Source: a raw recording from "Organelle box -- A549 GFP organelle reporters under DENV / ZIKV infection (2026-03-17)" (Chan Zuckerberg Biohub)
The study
Live A549 human lung adenocarcinoma cells, each well carrying one GFP-tagged organelle marker, were imaged in 3D every 6 h on a spinning-disk confocal, either uninfected (two replicate wells) or infected with Dengue or Zika virus.

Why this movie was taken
It is one of 17 uninfected control fields with this marker (wells A5 and B5; this one is B5), for comparison with 9 Dengue and 9 Zika fields. It was not chosen for what it shows and may be uneventful. Left: GFP-tagged G3BP1, a marker for stress granules, as the archive's maximum projection, which may not span the cells' whole depth. Right: label-free phase of the same field, one plane. Five frames, at 0, 6, 12, 18 and 24 h after the first frame; 0.353 µm per pixel. GFP is reduced in size, with fixed contrast and gamma 0.7; the brightest parts can saturate. Bleaching, drift and focus are not corrected. Cells can move, divide or detach unseen between frames. Fields of one well may overlap and are not independent replicates.

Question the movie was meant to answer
Without virus, how is the G3BP1 signal distributed in the cells, and do it, the cells' shape or their number change over 24 h?

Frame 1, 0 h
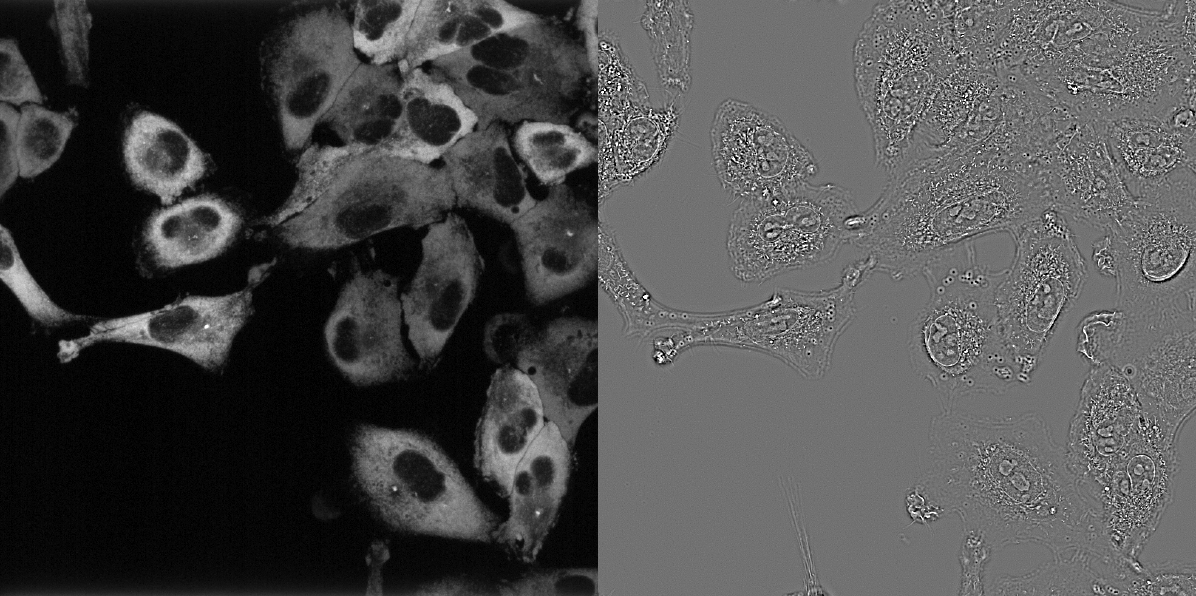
These A549 lung carcinoma cells carry GFP-tagged G3BP1, a cytoplasmic RNA-binding protein. From other work, when stress stalls translation initiation, ribosomes run off and the exposed mRNA draws G3BP1 into condensates, the stress granules; when translation recovers, they dissolve. Dengue and Zika RNAs and proteins are reported to bind G3BP1 and blunt this response, so these uninfected cells set the baseline for the protein's distribution, and for cell shape and number, over 24 h.

At the start, the cells look largely unstressed. G3BP1 is spread through the cytoplasm, reaching into thin processes, and is largely kept out of the nuclei, which stand out as dark ovals. No cell shows the many scattered granules of a full stress response. A few carry one or two bright spots, as beside the nucleus of the spindle-shaped cell in the close-up; these could be small granules or aggregates of tagged protein, and one frame cannot tell which. Cells differ in brightness, probably through expression level, though thickness contributes too.

The cells are subconfluent: some pack edge to edge in an island, while others sit in open space, elongated with narrow tails that suggest migration. Several contain two or lobed nuclear profiles, and phase shows granular, spread, adherent cells, with no clear mitosis.

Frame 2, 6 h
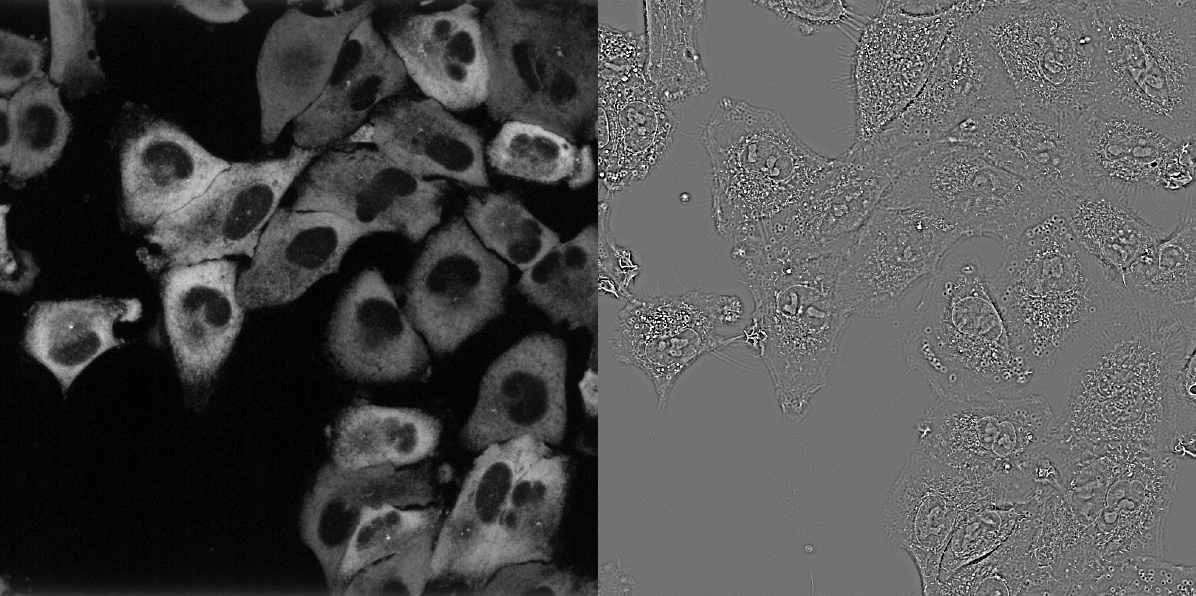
The cells have crawled and reorganised without a stress response: G3BP1 stays diffuse in the cytoplasm and largely outside the nuclei, with no cell filled with granules. That fits ongoing translation, though translation is not measured here. The pair that sat apart at 0 h has probably been absorbed into the island, where neighbours now meet along thin, tight borders. Lamellae and tapered tails at the free edges point to active migration, but six hours is too long to match every cell.

The spindle-shaped cell is gone in that form. A compact cell nearby, with a knob-like process and one juxtanuclear spot, may be the same cell after retracting its tail. If so, its spot either lasted or re-formed, which would suit an aggregate better than a transient granule.

One cell at the island's upper edge has probably entered mitosis. A cell there at 0 h had a dark nucleus with visible nucleoli; now phase shows neither nuclear outline nor nucleoli, the margin has pulled in and left retraction fibres, and G3BP1 in the centre reaches about half the cytoplasmic level, against 0.15 to 0.3 in neighbours. Loss of the nuclear envelope would let G3BP1 in, but overlying cytoplasm in a thickened cell could add to it. Cell number has risen only slightly, from about 27 to 32.

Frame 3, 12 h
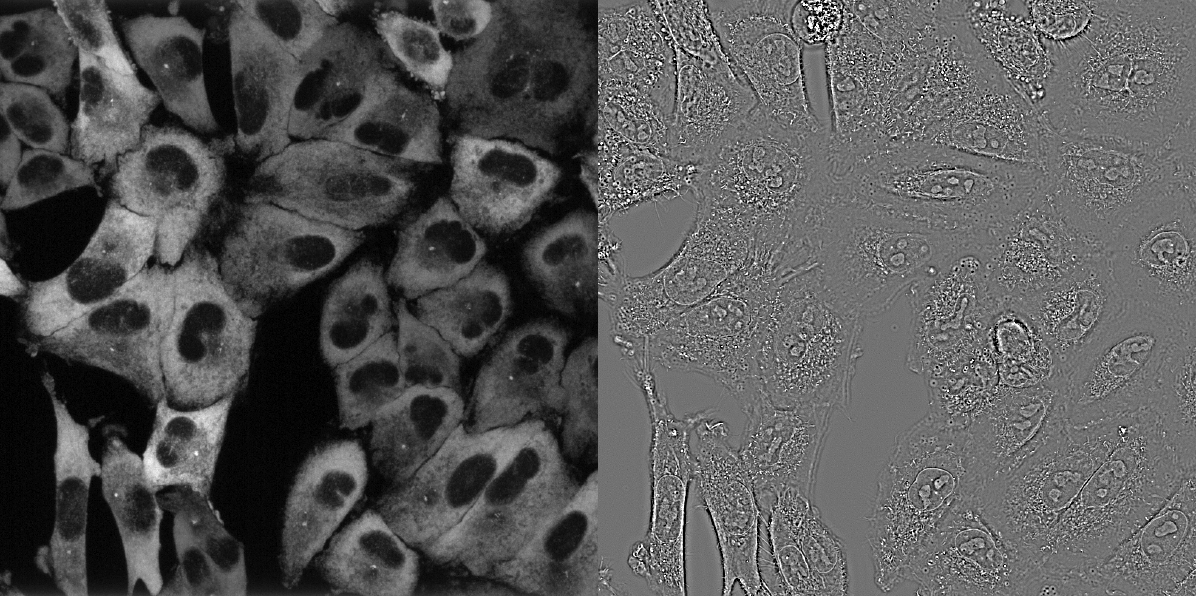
The cells are closing the open space and the field is more crowded, still without a stress response: G3BP1 remains diffuse in the cytoplasm and largely outside the nuclei. The cell with the kidney-shaped nucleus, probably the same one as at 6 h, has broadened from a tapered wedge and now shares tight borders with spread neighbours. Slender cells have appeared below it, most likely by crawling in from outside the field.

More cells are visible, about 41 against 32 at 6 h. Division probably contributes. Where one cell of the upper island had lost its nuclear outline at 6 h, two interphase cells now share a border, with dark nuclei and G3BP1 levels within about a tenth of that cell's; they are probably its daughters. A cluster of smaller cells also lies where larger ones sat, although no cell is caught dividing in this frame. Phase shows a rounded, refractile body at the top edge with little G3BP1 signal; it could be a dying cell or a rounded one lying above the projected depth.

Small bright spots recur in several cells, singly or in tight groups, often beside the nucleus in a dimmer zone, perhaps where organelles exclude cytosol. A few per cell without spreading argues against a growing granule response, and aggregates or a centrosome-linked pool remain possible.

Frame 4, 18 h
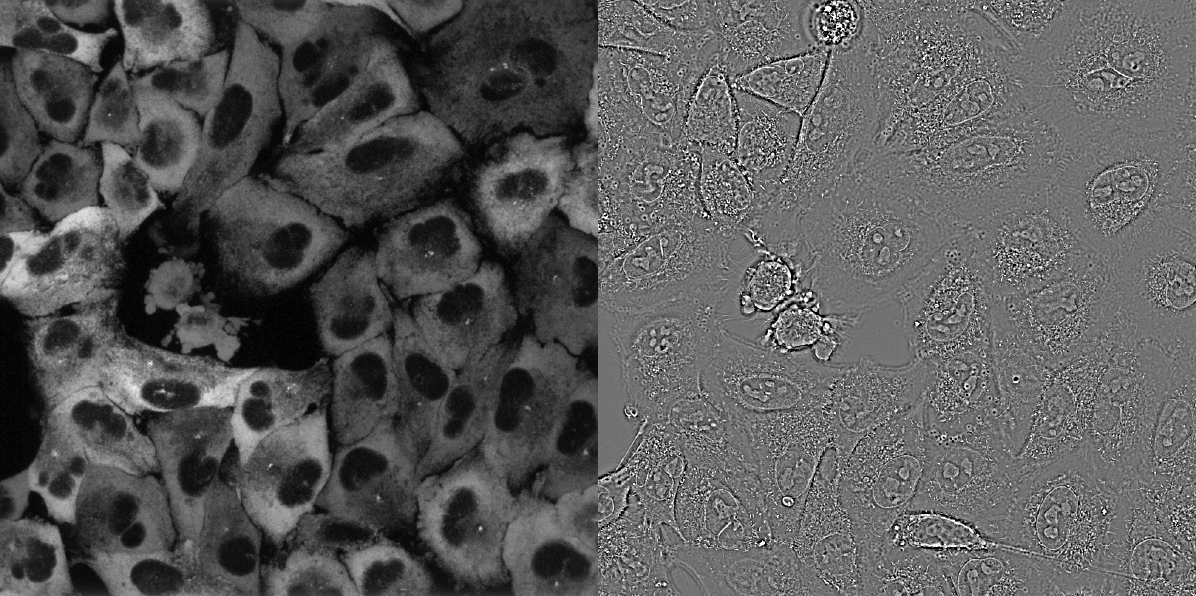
The layer is closing and filling, while two adjacent cells have rounded up and are blebbing in a gap about where the kidney-nucleus cell and its neighbour lay at 12 h. They may be those two cells, or daughters of one. Their similar size and contact, and a dark bar in one that could be condensed chromatin, fit late division, when the cortex often blebs; their ragged fragments fit apoptosis as well. They keep diffuse G3BP1 without obvious granules, so neither has visibly lost its cytoplasm.

Below them, spread cells now fill much of the former open space, and more nuclei are visible; division and immigration could both contribute. Several cells have unequal or multiple nuclear profiles, perhaps from lobed nuclei or imperfect chromosome segregation.

G3BP1 elsewhere remains diffuse, with one or a few juxtanuclear spots per cell, so no stress response has spread. The refractile body at the top edge still looks round after 6 h, which favours a dying or detached cell over ordinary mitosis.

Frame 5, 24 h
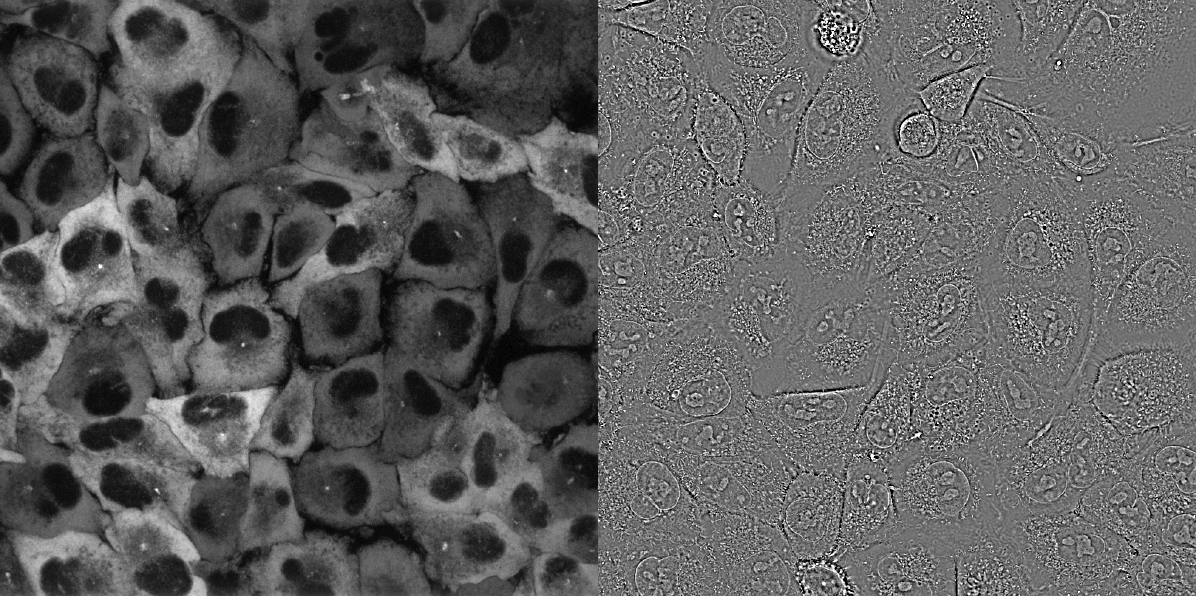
The cells have closed the gap and now form a nearly continuous layer, about 60 cells against 53 at 18 h, still without a stress-granule response. Two spread, adherent cells with clear nuclear holes occupy about where the blebbing pair stood, and no rounded remains are visible there. This fits late division followed by respreading, though the pair could have died and floated off while neighbours crawled in; a small curl of G3BP1-bearing material beside them could be a folded cell edge or a remnant.

The bright cell that bordered the gap is probably recognisable by the G3BP1-filled slit across its nucleus, likely a cytoplasm-filled nuclear fold. It has changed from a strip into a triangle as neighbours filled the gap, with little change in its visible area or mean G3BP1 signal. It again has a juxtanuclear spot, as do many neighbours. Such recurring spots suit an aggregate or centrosome-linked pool better than acute stress.

A compact cell near the right edge has probably entered mitosis: it has no clear nuclear hole, phase shows no nuclear outline or nucleoli, and fine fibres fringe its margin. The top refractile body remains round after 12 h, arguing further against mitosis there. A smooth round body and an angular, retracted cell have appeared nearby. The angular cell overlies irregular G3BP1-bright clumps, unlike scattered stress granules; it may be dying, or protein may have gathered in a folded edge.

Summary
G3BP1 is a cytoplasmic RNA-binding protein. From other work, when stress stalls translation initiation, exposed mRNA draws it into stress granules, which dissolve on recovery; in A549 cells with GFP-tagged G3BP1 they can form within minutes (PMC12978184). These uninfected cells showed no such response in any of the five frames: G3BP1 stayed diffuse and largely outside the nuclei, with only one or a few bright spots in some cells. A Zika-infected field of the same experiment fills many cells with scattered granules from 12 h, so a response of that kind would have been visible here.

The cell layer changed much more. At 0 h the cells formed a loose island with spindle-shaped and paired cells in open space. By 6 h neighbours had joined along tight borders, lamellae and tapered tails suggested crawling, and one cell had probably entered mitosis. By 12 h two likely daughters lay in its place and more cells were present, so division and immigration probably both contributed. At 18 h two touching cells were rounded and blebbing in the remaining gap. By 24 h spread cells occupied that place, the layer was nearly continuous, and another cell looked mitotic. A refractile body from 12 h, and a round body and a retracted cell at 24 h, suggest occasional death or detachment.

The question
The movie answers partly. All five frames clearly show G3BP1 diffuse in the cytoplasm and low in interphase nuclei, with brightness differing between cells and few spots. That overall pattern does not visibly change, although brief granules could form and dissolve within six hours. Shape does change: tapered or isolated cells at 0 and 6 h give way to mostly polygonal, tightly bordered cells at 18 and 24 h. Visible cell number rises steadily, by hand count about 27, 32, 41, 53 and 60 including cells cut by the edge, and the cells cover roughly 40% of the field at the start and 85% at the end. The frames cannot separate division from immigration, and uncorrected bleaching, drift and focus prevent a judgement of protein amount. This is one field of one well.

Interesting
1. Juxtanuclear G3BP1 spots, single or in tight groups, recur in many cells without multiplying as the layer fills. They could be tagged-protein aggregates, a centrosome-associated pool or small granules. I am confident they recur, also in other uninfected fields, but not of their identity. Co-staining for pericentrin, eIF3 and poly(A) RNA, plus cycloheximide, which dissolves stress granules, would separate these.

2. Nuclear exclusion weakens in two cells, one in the upper island at 6 h and a compact cell near the right edge at 24 h. G3BP1 in their centres reaches about 0.5 and 0.65 of the cytoplasmic level, against 0.15 to 0.35 in sampled neighbours, while phase shows no nuclear outline or nucleoli and fine fibres at the margin. Rounded mitotic cells in other uninfected fields look alike, so G3BP1 probably enters as the envelope breaks down in mitosis, although overlying cytoplasm adds to the signal. Confidence in mitosis is moderate. A chromatin or lamin marker, single z-planes and imaging every few minutes would test it.

3. Many cells have lobed or multiple nuclear profiles, and some contain cytoplasm-filled slits. These could be folds or segregation errors. I am confident of the shapes, not the cause. Lamin and DNA staining in 3D, with lineage tracking and untagged A549 controls, would distinguish them.

